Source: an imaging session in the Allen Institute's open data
# The picture being repeated sets the level of inhibitory activity in mouse visual cortex

More than half of the inhibitory neurons recorded in this mouse's primary visual cortex seemed at first to ignore the pictures it was watching. Their activity only rippled when a picture flashed, and it surged when a flash was left out. Over tens of seconds, however, these same cells depended strongly on which picture was being repeated. One picture held their calcium signal 48% above baseline and another only 13%, and nearly all of them agreed on which pictures were high and which were low. A small group of deeper cells ranked the pictures the opposite way.

The simplest reading is that these cells are active on a blank screen, that repeated pictures hold them down, and that some pictures hold them down much harder than others. The evidence comes from one session in one mouse.

## The circuit and the experiment

Inhibitory neurons in the cortex fall into a few families. Parvalbumin (PV) cells inhibit the cell bodies of excitatory neurons, and somatostatin (SST) cells inhibit their dendrites. Cells that make vasoactive intestinal peptide (VIP) mainly inhibit SST cells, which inhibit them in return. Other families populate layer 1. SST cells favour strong stimuli, whereas VIP cells favour weak ones and can be suppressed by high contrast (Millman et al., 2020, eLife).

In this adult female mouse, inhibitory neurons of all families were targeted with the calcium indicator jGCaMP8s. The recording covers 480 distinct cells in eight planes, from 45 to 329 µm deep, sampled about 11 times a second. Their families are unknown, so the groups below are named for what they do. Activity is given as the percentage by which fluorescence exceeds a cell's baseline, and differences are in percentage points.

For an hour, one of eight natural pictures flashed for 250 ms every 750 ms. The mouse earned water by licking when the picture changed. The pictures were its training set, so they are taken to be familiar. On 149 occasions a flash was omitted. Five minutes of grey screen preceded and followed the task, and a short film was repeated at the end.

The mouse ran for 83% of the task and licked impatiently, starting a bout about every 4 s. It responded to 60% of changes, against 32% of repeats at the same delay since its last lick. Its premature licks postponed the changes, so one picture often repeated for a long stretch, with a median of 24 flashes and a maximum of 160.

## 1. The flashes hold down more than half of the inhibitory cells

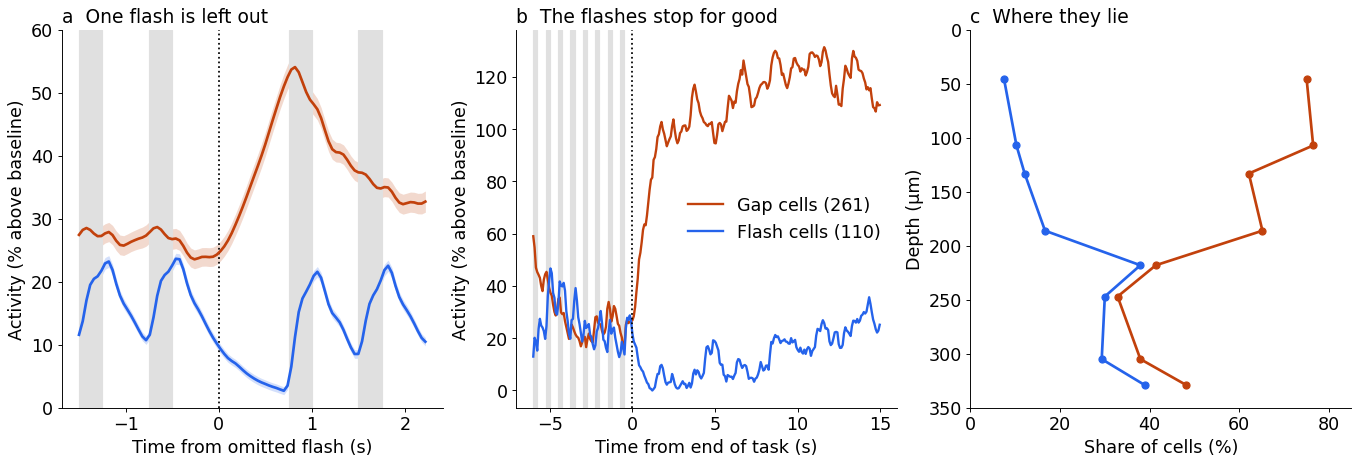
*Grey bars mark flashes. Panel a averages 148 omissions; panel b is the single moment when the task ended.*

When a flash was omitted, 261 cells (54%) became more active and 110 (23%) became less active. At randomly chosen ordinary flashes, no more than three cells met the same standard. I call the first group gap cells and the second flash cells.

Flash cells rose by about 10 points with each picture, reaching half of their peak 90 ms after its onset. Gap cells rippled by about 3 points, rising before each flash and sagging after it. During an omission they climbed from 24% to 54%, and they turned downward only when the next flash arrived. The climb was present when the mouse ran steadily throughout.

Gap cells made up 71% of the cells above 150 µm and 39% of those below 230 µm. Flash cells went the other way, from 10% to 32%. Gap cells were also smaller, about 12 µm across against 15 µm, partly because deep cells were larger.

The omission response looks like the start of a longer recovery. When the task ended, gap cells climbed again and, with no flash to interrupt them, reached 98% within about 2 s. They averaged 80% over the next five minutes of grey screen, against 26% during the task. The reverse happened when the task began: they fell from about 60% on the opening grey screen to 14% in the first minute of flashes. Across all cells, those that rose most during omissions were largely those that fell most at the start of the task (rank correlation 0.75).

VIP cells are known to be suppressed by familiar pictures and to ramp up during omissions (Garrett et al., 2020, eLife). The small, superficial gap cells probably include many of them, although a group this large is unlikely to be a single family. Their activity stayed high for minutes, long after any expectation of a flash should have lapsed. Release from suppression could therefore explain much of the omission response, although a surprise signal is not excluded. Not every stimulus suppressed them: the film's opening 10 s drove them to 116%, against 15–61% at its nine later showings.

## 2. Gap cells share one ranking of the pictures

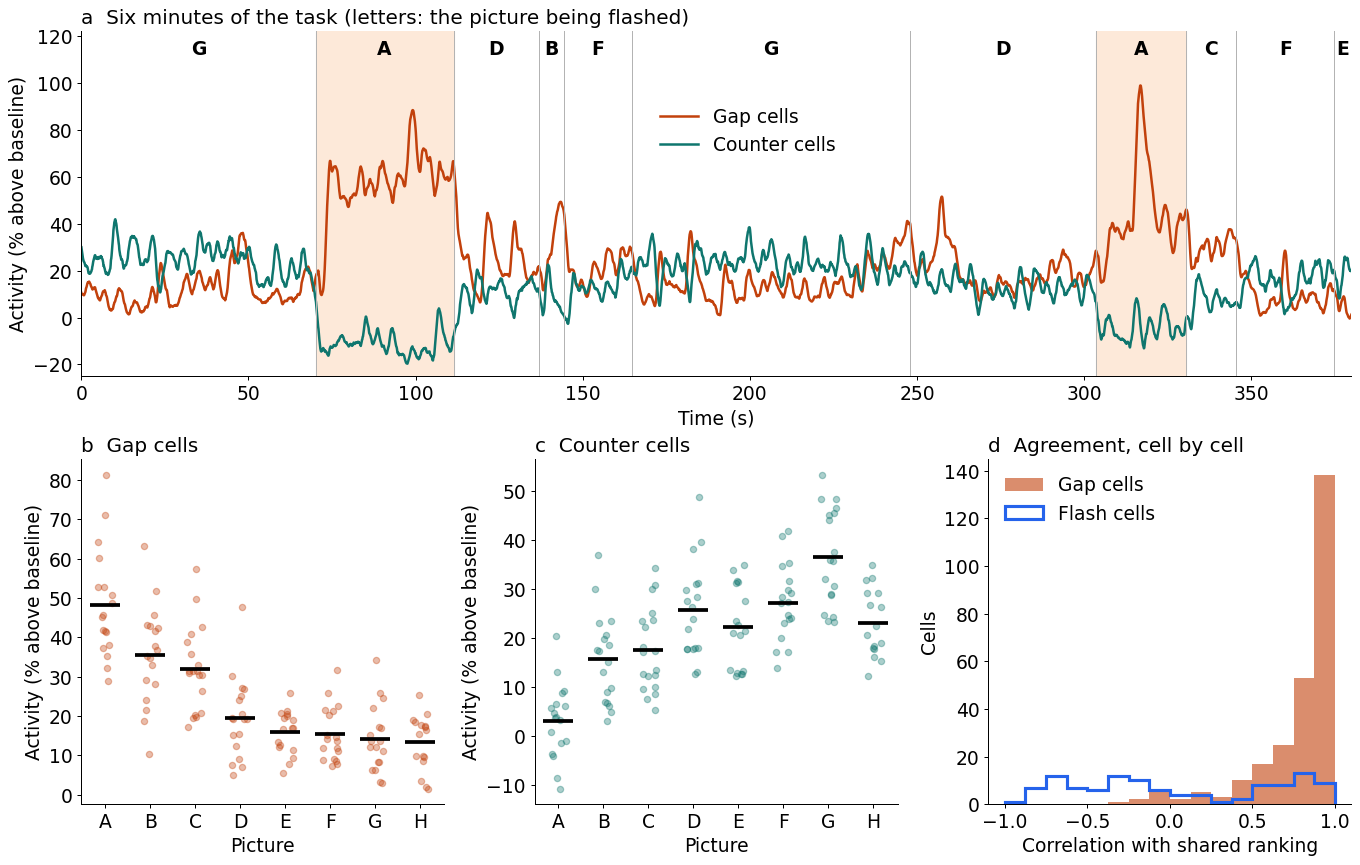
*Pictures are lettered by their effect on gap cells. Each dot in b and c is one stretch of repeats, from the sixth flash onward; bars are means. Counter cells are described in the next section.*

Gap cells settled at 48% under picture A, 36% under B and 32% under C. The other five pictures held them between 13% and 20% and did not differ reliably. Picture A was the best picture for 180 of the 261 cells, where an even spread would give about 33. It was the top picture for the gap cells at all eight depths. In all, 233 gap cells followed the group's ranking with a correlation above 0.5, and none opposed it that strongly.

Away from changes and omissions, picture identity predicted 40% of the flash-to-flash variance of the group's activity in held-out stretches. Running and licking together predicted less than 1%. The difference remained during fast running without licks, when A gave 54% and H gave 17%. It was stable across the hour, with A at 47% in the first half and 50% in the second. It was also present in the uncorrected fluorescence, and about 3.6 times larger in the cell bodies than in the surrounding mesh of processes. Pupil size was not available, so a change in arousal caused by particular pictures remains possible. The mouse, however, made false licks at similar rates under all eight (21–29% of eligible flashes).

The level persisted through omissions. About a second after the last picture had vanished, the pattern across gap cells identified that picture on 90% of 114 held-out occasions, where chance is 12.5%. Lingering calcium contributes to this, and estimates of the underlying spiking scored only about 40%. The omission added a broadly similar amount to either kind of background: 21 points under A–C and 28 under D–H.

Earlier work on this task found that VIP activity during omissions carries no information about the preceding picture (summarised in Najafi et al., 2025, iScience). The two results may be compatible, since the present population is broader and the measure includes the standing level on which the surge rides.

Picture A probably acts as a weak suppressor more than as a strong driver. Even under A, gap cells stayed below their level on the final grey screen, and across all cells those that most favoured A over G also most favoured grey over the task (rank correlation 0.74). My guess is that A has little contrast in the part of the visual field served by this patch of cortex. The pictures were not available to check this. If the guess is right, another patch would have a different ranking.

## 3. A small, deep group ranks the pictures in reverse

Flash cells did not agree among themselves. The picture preferences of two flash cells had a median correlation of 0.08, against 0.72 for two gap cells. Thirty-eight flash cells followed the gap cells' ranking, and 28 of these lay between 186 and 247 µm. Another 27 opposed it, with correlations below −0.5. I call these counter cells.

Counter cells sat at 3% under picture A and 37% under G. Nineteen of the 27 lay in the two deepest planes, at 305 and 329 µm, which held only 23% of all cells. They were nearly inactive on the grey screen. Their reversal was reproducible: every cell picked out as reversed in one half of the stretches was still negatively correlated in the other half. Its size is less certain, because the surrounding tissue brightens under A and that light has to be subtracted. With half the usual subtraction nearly all still leaned the opposite way; with none, 17 did, and only four strongly.

These properties suggest SST cells that are recruited by strong pictures and that suppress the gap cells above them. With picture, movement and slow drift accounted for, however, moments of high counter-cell activity were not moments of low gap-cell activity (correlation +0.07, though its sign depends on the same subtraction). The 38 like-minded flash cells, in contrast, fluctuated closely with the gap cells (+0.63). Shared excitation could hide an inhibitory connection, but the two groups could equally inherit their opposite preferences from elsewhere. The connection remains unproven.

## 4. After a change, the ranking takes several flashes to settle

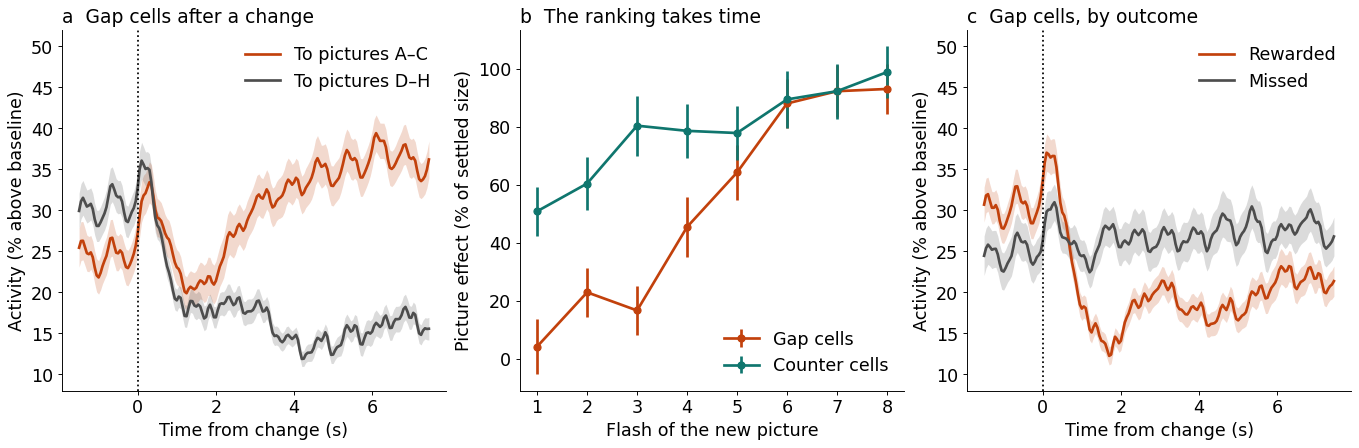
*Shading and error bars are standard errors. Panel a pools rewarded and missed changes. Panel b allows for the previous picture and the time in the session. Panel c shows plain averages.*

Gap cells did not move straight to a new picture's level. They rose briefly at the change, then dipped, mainly when the mouse stopped to drink. Only after about 2 s did the high and low pictures clearly part. Over the first three flashes, the new picture's effect was 4%, 23% and 17% of its settled size. It reached 45% on the fourth flash and 88% on the sixth. Counter cells were quicker, at 51% on the first flash and 80% on the third.

Slow calcium signals exaggerate this delay. Estimates of the underlying spiking gave gap cells 63% of the settled effect on the first flash, 41% on the second and third, and the full effect from the fourth. Both measures therefore show a weakened ranking for about 2 s. Drinking is not required, since the ranking emerged about as slowly after the 57 missed changes, although the mouse braked at most of those too. Nor is a lick sufficient, since 439 false licks at an unchanged picture left the ranking largely intact.

A slower climb followed. In long stretches of A, B or C, gap cells rose from 31% at flashes 6–10 to 42% at flashes 21–25, and 17 of 21 such stretches showed a rise. Recovery from reward may contribute, since 16 began with one. Under the other pictures there was no reliable change (14% to 16%).

Adaptation is one possible cause. A newly arrived picture drives fresh inputs, so even a weak one may recruit enough inhibition to hold the gap cells down. As those inputs adapt, the gap cells would escape under weak pictures and stay suppressed under strong ones.

## 5. Recent pictures and rewards alter the next few seconds

Flash cells did adapt, but too quickly to explain the gap cells' slow course. With the mouse running and the pictures matched, their early response was 11.6 points to a changed picture and 7.7 to a repeated one, starting from the same level. Of the 110 cells, 85 responded more to the change. The extra response was gone by the second flash, even when the mouse kept running, and there was no further decline between flashes 6 and 25. The response was no larger for rewarded changes than for missed ones (10.8 against 11.7 points).

Flash cells also made a larger jump after an omission, 12.6 points. That jump started from a much lower level, though, and peaked slightly below an ordinary response (21% against 23%). It is weak evidence for any added response to the returning picture.

Reward left a longer mark on gap cells. During drinking they were 15 points lower than after a miss, allowing for picture and time in the session. Much of this could reflect the halt in running and the brain movement it brings. But from about 4 to 7 s after the change, when the mouse ran equally fast after either outcome (28 and 27 cm/s), they were still 6 ± 2 points lower (estimate ± standard error). A lingering drop in arousal after drinking, or slow recovery from the halt, could be the cause. The comparison is imperfect, because 32 of the 57 misses came in the first nine minutes.

## 6. Running lifts most cells, by amounts that depend on depth and scene

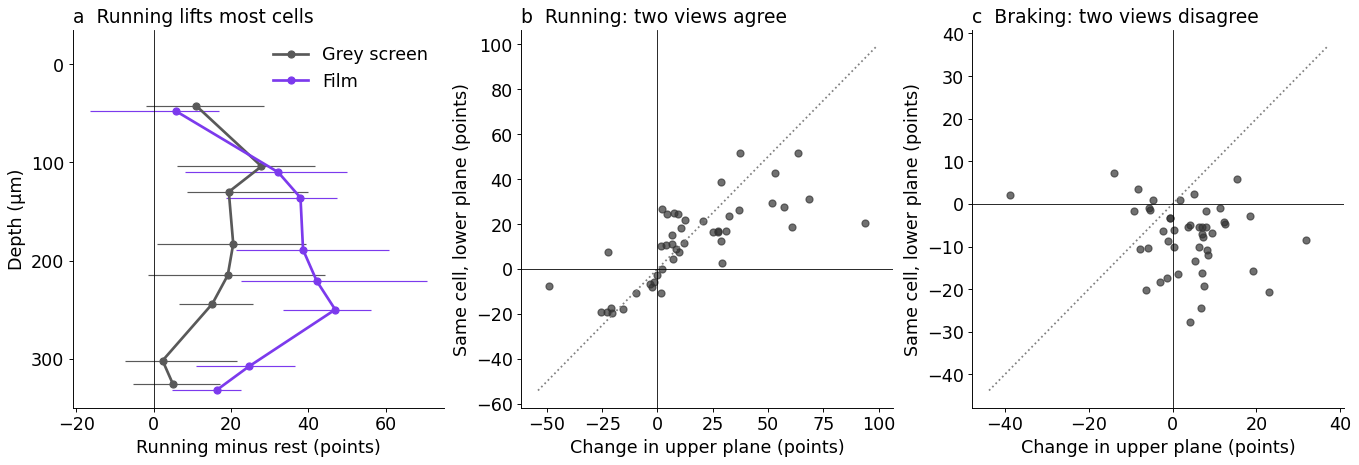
*Panel a shows medians and the middle half of cells. In b and c, each dot is a presumed single cell seen in two neighbouring planes; dotted lines mark perfect agreement.*

Running explained little during the task, when the mouse almost never rested for long. On the grey screen afterwards, running raised 243 cells (51%) and lowered 41 (9%), where about 24 in total would be expected by chance. During the film it raised 268 and lowered 19.

Gap cells went from 65% at rest to 90% while running on the grey screen, and from 19% to 58% during the film. A resting mouse facing a blank screen thus had more active gap cells than a running mouse doing the task. Counter cells barely rose with running on grey (4% to 7%), but went from 19% to 39% during the film.

Depth mattered as well. During the film, the median cell gained 32–47 points in the planes from 107 to 247 µm, but only 6 points in layer 1. In the two deepest planes it gained 5 points or less on grey and 16–25 during the film. These estimates rest on only 72 s of rest on grey and 45 s during the film.

In earlier work, VIP and PV cells responded to locomotion even in darkness, whereas SST cells needed visual input (Pakan et al., 2016, eLife). A grey screen was input enough there, so counter cells only partly resemble those SST cells. Gap cells may receive a direct signal of the animal's state, while in counter cells running may mainly amplify visual drive.

## 7. The apparent signal before a lick is partly brain movement

The mouse braked hard before it licked, slowing from about 36 to 3 cm/s and passing 15 cm/s roughly 0.2 s before its tongue arrived. Around these stops, 46 cells brightened and 123 dimmed by more than 10 points. The brightening began about half a second before the lick. The same cells behaved similarly at stops on the grey screen with no lick, so they could easily be mistaken for cells that signal braking.

The cells visible in two neighbouring planes undermine that reading. A real change in firing should look the same in both views. Across 46 such pairs, it did for picture preference (correlation 0.72), omissions (0.73) and sustained running (0.74). For braking it did not (−0.25). On average the upper view brightened by 3 points while the lower view dimmed by 8, as expected if the brain shifts vertically when the animal brakes. Some real change in firing may be mixed in, but the sign of a single cell's braking response cannot be trusted.

Evidence for an earlier signal was modest. Behaviour and context before a flash predicted a false lick with a score of 0.72, on a scale where 0.5 is chance and 1 is perfect. Adding the activity pattern across all cells raised this to 0.77, a gain that small movements could also explain. The mean level of the gap cells added nothing. Likewise, the mouse licked at 55% of flashes that followed an omission, against 26% of ordinary flashes, yet the size of the gap cells' surge did not detectably predict which of those flashes drew a lick.

## What this suggests about the circuit

In this patch of cortex, the background level of inhibitory activity depended on which familiar picture was repeating, how long it had been repeating and whether the mouse had just stopped to drink. Averaging over pictures, or measuring each flash against the moment before it, would hide most of this.

If many gap cells are VIP cells, their shared level could act as a slow gain control, relieving excitatory neurons of SST inhibition when the local input is weak and restoring it when the input is strong. That function is a guess, since no excitatory cells were targeted. It predicts that the ranking should follow the contrast within the local receptive field, and that silencing the deep counter cells should flatten it.

